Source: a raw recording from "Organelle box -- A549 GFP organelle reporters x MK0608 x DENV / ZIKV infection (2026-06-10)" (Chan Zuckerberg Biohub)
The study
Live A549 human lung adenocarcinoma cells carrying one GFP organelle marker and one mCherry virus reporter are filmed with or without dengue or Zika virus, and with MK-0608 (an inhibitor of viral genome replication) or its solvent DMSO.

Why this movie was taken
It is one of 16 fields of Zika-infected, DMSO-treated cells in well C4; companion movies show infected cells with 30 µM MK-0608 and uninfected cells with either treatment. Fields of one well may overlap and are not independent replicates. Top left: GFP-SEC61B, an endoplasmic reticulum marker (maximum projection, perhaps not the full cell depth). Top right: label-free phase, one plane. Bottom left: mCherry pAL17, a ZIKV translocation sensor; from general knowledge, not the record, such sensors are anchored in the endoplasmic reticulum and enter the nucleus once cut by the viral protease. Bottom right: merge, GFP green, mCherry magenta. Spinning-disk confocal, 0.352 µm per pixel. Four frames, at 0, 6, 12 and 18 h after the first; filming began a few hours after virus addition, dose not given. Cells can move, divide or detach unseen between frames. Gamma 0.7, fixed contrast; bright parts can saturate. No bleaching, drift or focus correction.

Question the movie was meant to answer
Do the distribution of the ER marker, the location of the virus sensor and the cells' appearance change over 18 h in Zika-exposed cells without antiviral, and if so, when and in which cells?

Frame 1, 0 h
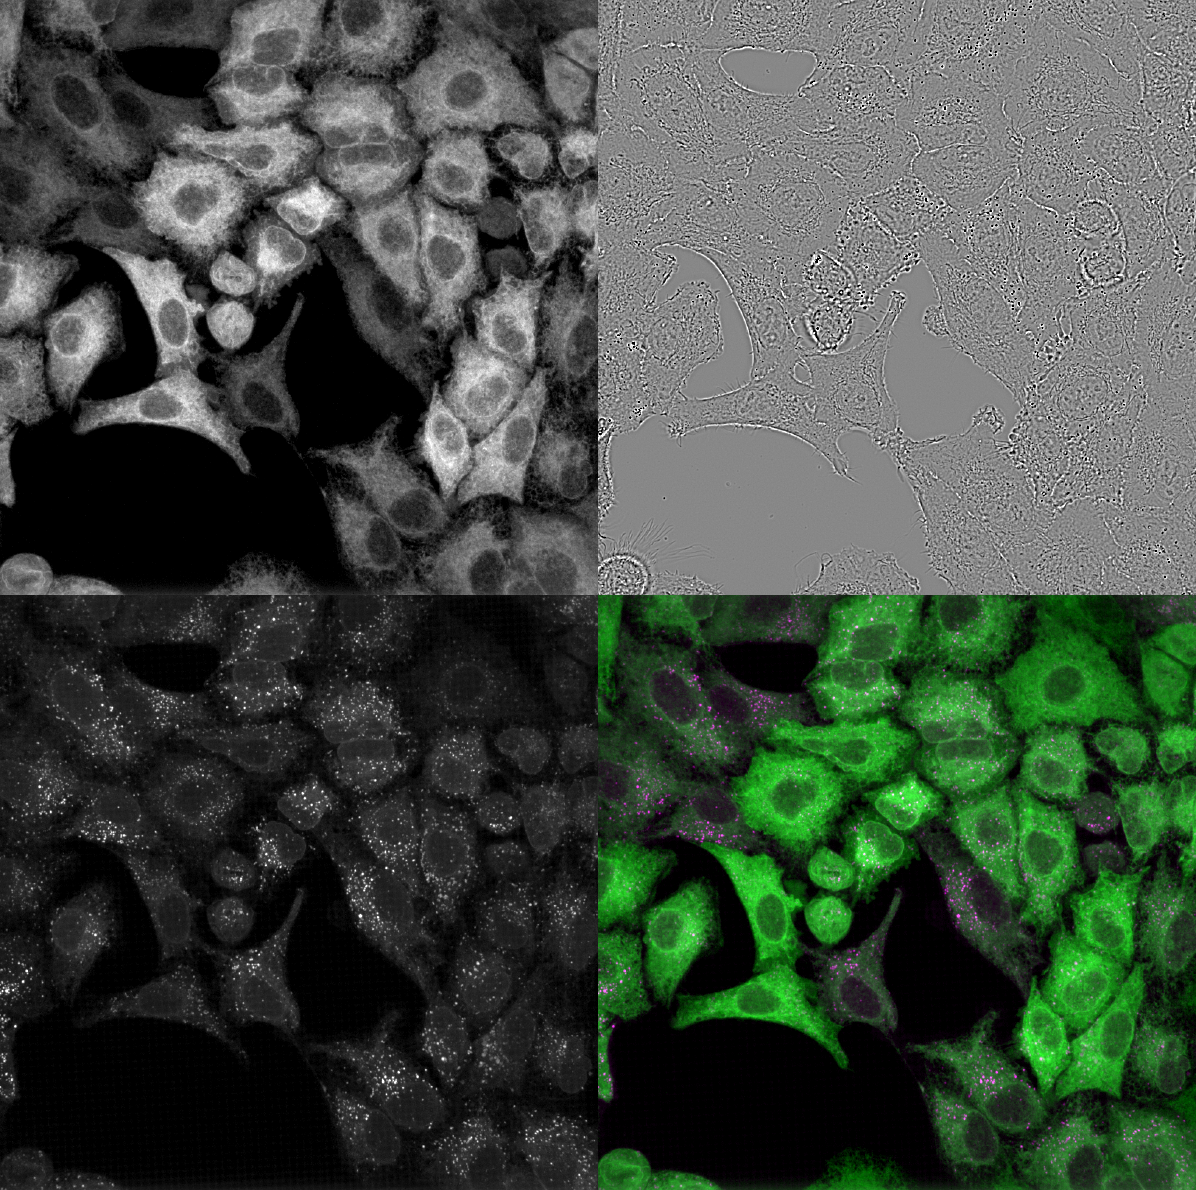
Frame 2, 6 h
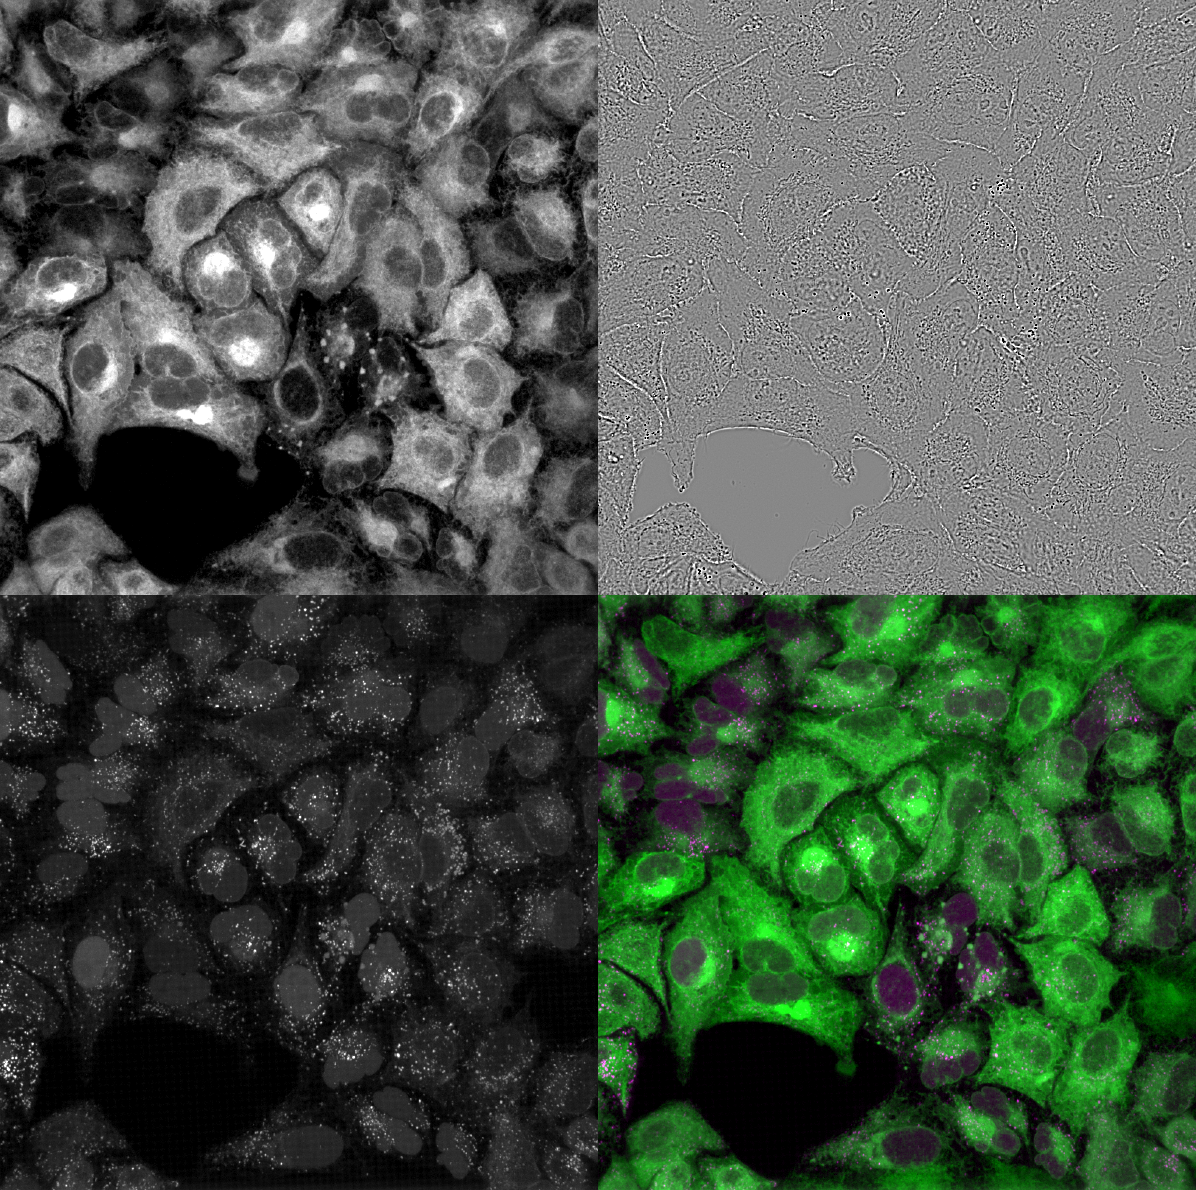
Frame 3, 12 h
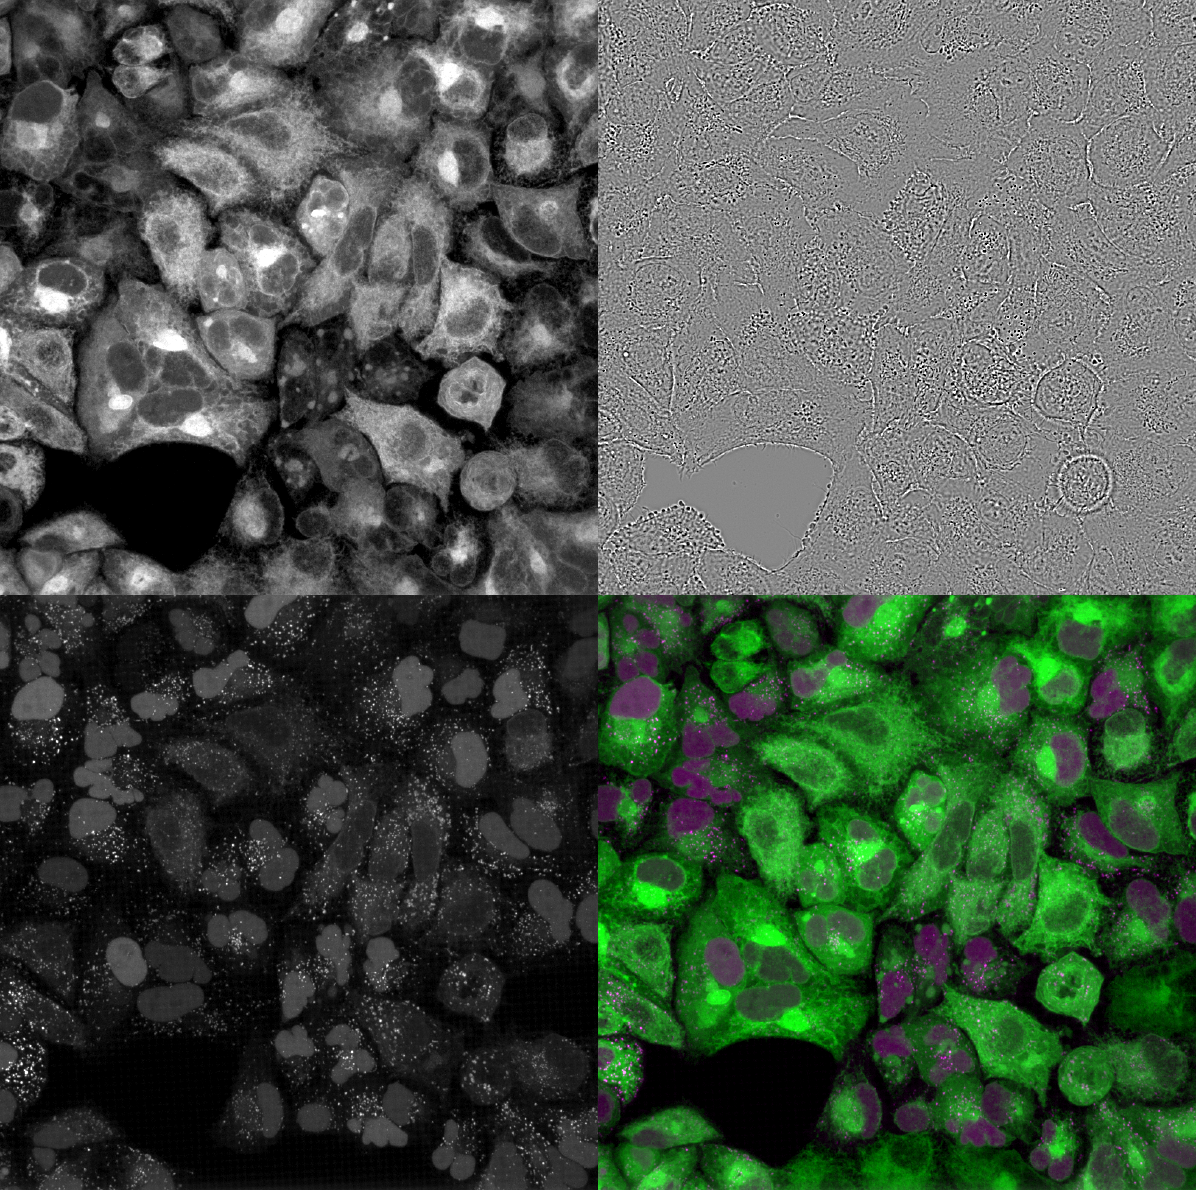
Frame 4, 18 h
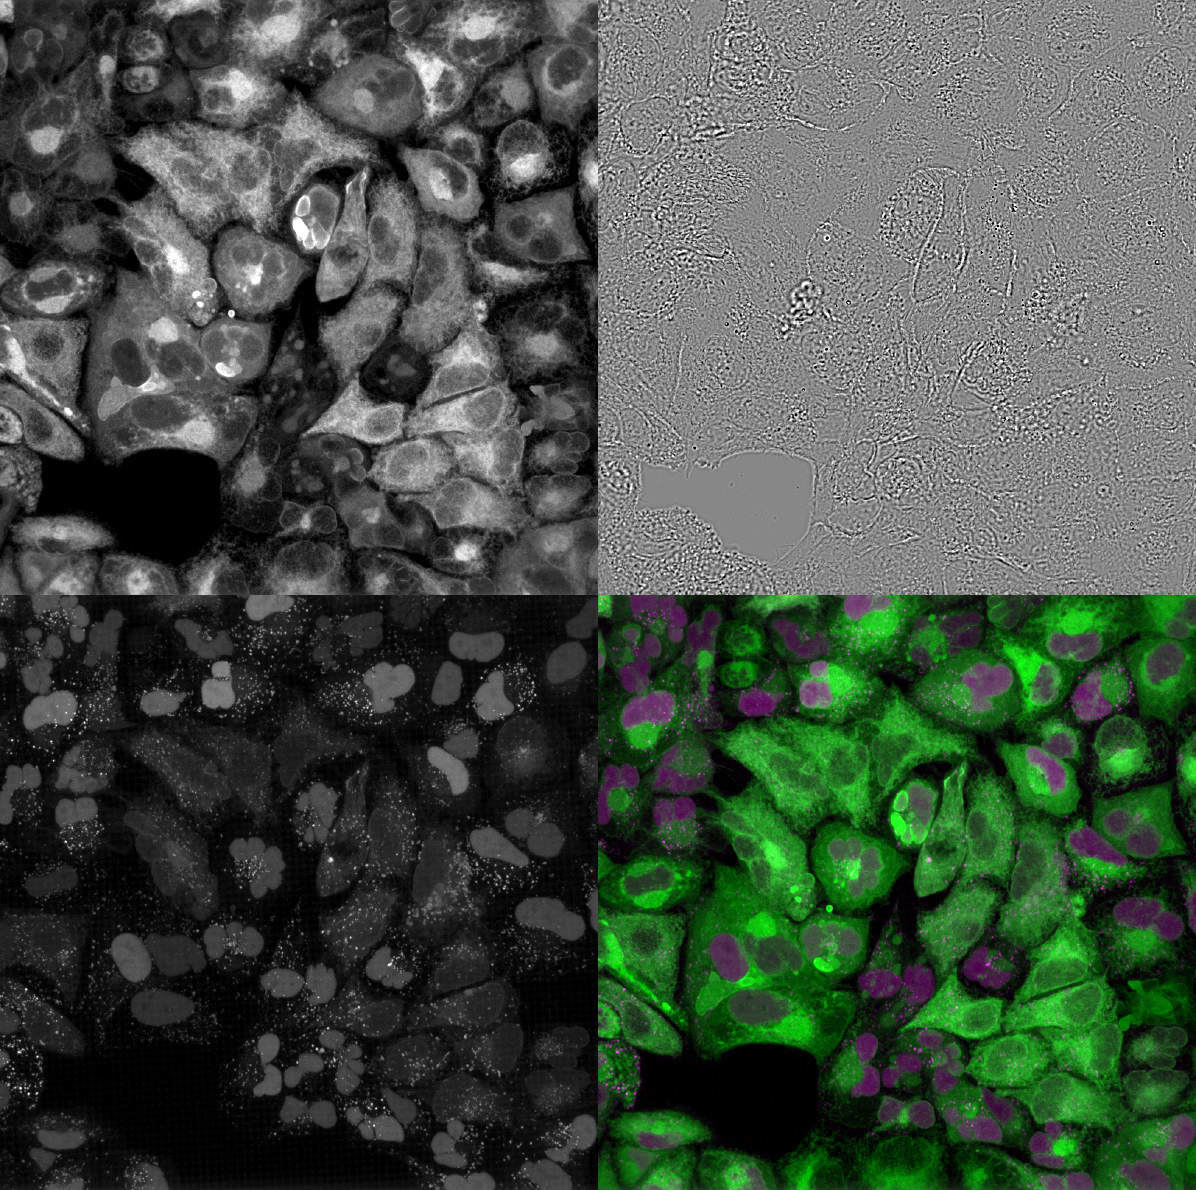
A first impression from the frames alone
Most of the clear late nuclear and cell damage falls in one stationary quartet already distinctive at 0 h. In all four frames, four cells keep nearly the same arrangement while neighbours spread and rearrange. At 0 h two have juxtanuclear SEC61B and two are rounded. At 6 h all four are small with compact ER masses. By 18 h they correspond to the fragmented nucleus, the sensor-filled rosette, the refractile blebs and a lobed nucleus with a dense ER mass. The notes describe these outcomes separately and do not link them to one starting group. The rounded pair may be recent daughters that respread with crowded ER, so a small post-mitotic cell, kinship, or very early infection could prime this course. Uninfected cells of this line can also have crowded ER, so an ER already gathered before infection may be a predisposition and not a result. Identity across 6 h gaps is inferred from position.

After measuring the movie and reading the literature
Damaged quartet is real but not shown special
Four neighbouring Zika-exposed lung cells can be followed by position to four altered cells 18 hours later, but most of the misshapen nuclei in the field lie elsewhere, and whether the cells' early appearance foretold their fate cannot be tested with so few frames.

Two tests the claim needs could not be run: tracking through the 6 h gaps, and comparing fates of enough cells by starting state. So whether the early look of these cells foretold their fate cannot be told.

What is seen: four adjacent cells keep their arrangement through all four frames, with drift of no more than about 7 pixels. At 0 h two have endoplasmic reticulum (ER) gathered beside an indented nucleus and two are rounded, possibly just divided. At 18 h their positions hold a lobed nucleus with bright ER rings, a rosette nucleus full of virus sensor, a blebbed remnant, and a lobed nucleus with dense ER. The remnant is the weakest link.

Most lobed nuclei are not in the quartet: 3 of 10 clear ones by eye, or 3 of 15 with doubtful ones. For outright collapse its share is larger, about 2 of 4 that I could point to. The quartet is not ahead of its neighbours: at 6 h, 3 of 4 dim cells just below have more nuclear sensor than any quartet cell.

Evidence on priming is mixed. Against it, the region of those dim cells held spread, uncrowded cells at 0 h, and later shows sensor-filled lobed nuclei. One same-field cell with a similar C-shaped nucleus, though dimmer ER, stays intact with little sensor. One rounded cell in C4_6 has a plausible healthy successor. For it, the two crowded quartet cells rank highest for ER concentration among bright peaks in four infected fields, and a bright crowded cell in C4_10 probably also ends as a fragmented, ringed cell. Two uninfected cells with bright crowded ER appear to divide and survive, which shows that crowding is not by itself a sign of infection but does not test priming by it.

The likeliest account is ordinary infection proceeding at different speeds, grouped in hindsight; the crowded pair may already have been infected at 0 h, which my sensor ratios cannot decide. Gathering of ER beside the nucleus in Zika-infected cells is published (PMC10754076; PMC7708840), as is a comparable sensor entering nuclei in dengue infection (PMC9640912). Maximum projection, gamma and saturation can exaggerate ER compaction and bright rings, but the lobing also shows in the sensor channel. All infected DMSO fields come from one well. The record reports no result. Only an untested starting-state link would be new, so interest is low.

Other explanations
1. The two crowded cells were already in early infection at 0 h: about 40%, compatible with the best explanation. For: gathered ER, indented nuclei, high ER rank, C4_10 cell. Against: the quartet is not ahead in sensor at 6 h. Nuclear/peripheral sensor ratios (2.2, 4.7) are no proof: the look-alike gives 2.6, C4_1 cells 1.1 and 5.7, uninfected crowded cells about 1.45; the annulus version gives 1.29 and 0.84.

2. Crowded ER before infection predisposes to damage: about 9%. For: (d), (e), (g). Against: (a), (b). Not necessary for lobing if the region-level link in (a) holds; sufficiency under infection is untested.

3. Recent mitosis or kinship primes: about 5%. For: adjacent similar rounded pair, one with a plate-like bar. Against: one C4_6 cell. The second rounded pair in the main field becomes sensor-filled without clear fragmentation, identity weak.

4. Local infection cluster or shared local dose: about 20%, compatible with the best explanation. No spatial test run.

5. Identity error: about 15% for the remnant, under 10% for each other cell.

6. Imaging artefact: under 5% for the lobing, which is seen in mCherry as well as in GFP. Maximum projection can overlay ER on a nucleus and exaggerate compaction or indentation, most in rounded thick cells; gamma, fixed contrast and saturation exaggerate the bright rings and hide structure in bright cells. Choosing a quartet from one field after seeing the outcome is selection, and could by itself create the apparent link.

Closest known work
Nearest: PMC10754076 (opened). Zika concentrates host ER into perinuclear main replication compartments, rising from 16 hpi, filmed in HeLa. Same: ER gathering beside the nucleus in some cells before others. Differs: no test of starting state or lineage. What would be left as new is only the untested starting-state link.

Also opened: PMC9640912, ER-anchored protease-released nuclear reporter in dengue-infected U2OS; reporter enters nuclei from about 8 hpi and perinuclear ER rises with it. PMC7708840, dense ER crescent by the nucleus in Zika-infected U87, 48 h. PMC13517270, Zika compartment at the nuclear periphery around the centrosome. PMC5826272, wide cell-to-cell variation and no clear early effect of cell-cycle genes on dengue infection; bears weakly on mitotic priming (RNA, dengue). PMC10766649, SUN2 and cytoskeleton in flavivirus replication; passages read show no nuclear-shape result.

Not opened, abstract or title only: PMC5180086, PMC9093132, mitotic abnormality and death in Zika-infected neural progenitors, where virus is the cause.

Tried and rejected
- Annulus sensor ratio at 0 h: contaminated by neighbours; kept only as reported above.
- Hand-placed nucleus/periphery ratio: high in a never-damaged cell too, so not evidence of infection.
- Fixed-threshold segmentation across movies: low-solidity objects also appear in the uninfected movie (3-13 per frame) and with MK-0608 (4-10), against 14-25 in infected DMSO fields at 12-18 h; puncta drive many, so not used as a damage rate.
- Single-frame solidity count, 31 objects: includes cytoplasm and touching nuclei; replaced by crops.
- Systematic list of crowded starters with fixed-position strips: many peaks are ordinary spread or overlapping cells, and strips do not follow moving cells, so no fate rate was taken. The list missed the uncrowded look-alike and C4_1 (320,170). The uninfected pair scores 2.04 and 1.94 on it, lower than the quartet although equally bright (230, 221).
- C4_1 cells at (245,195) and (385,210): bright crowded cells nearby at 18 h look intact, but links are not secure; no longer counted as counter-examples.
- Fates in D4_4 not scored.

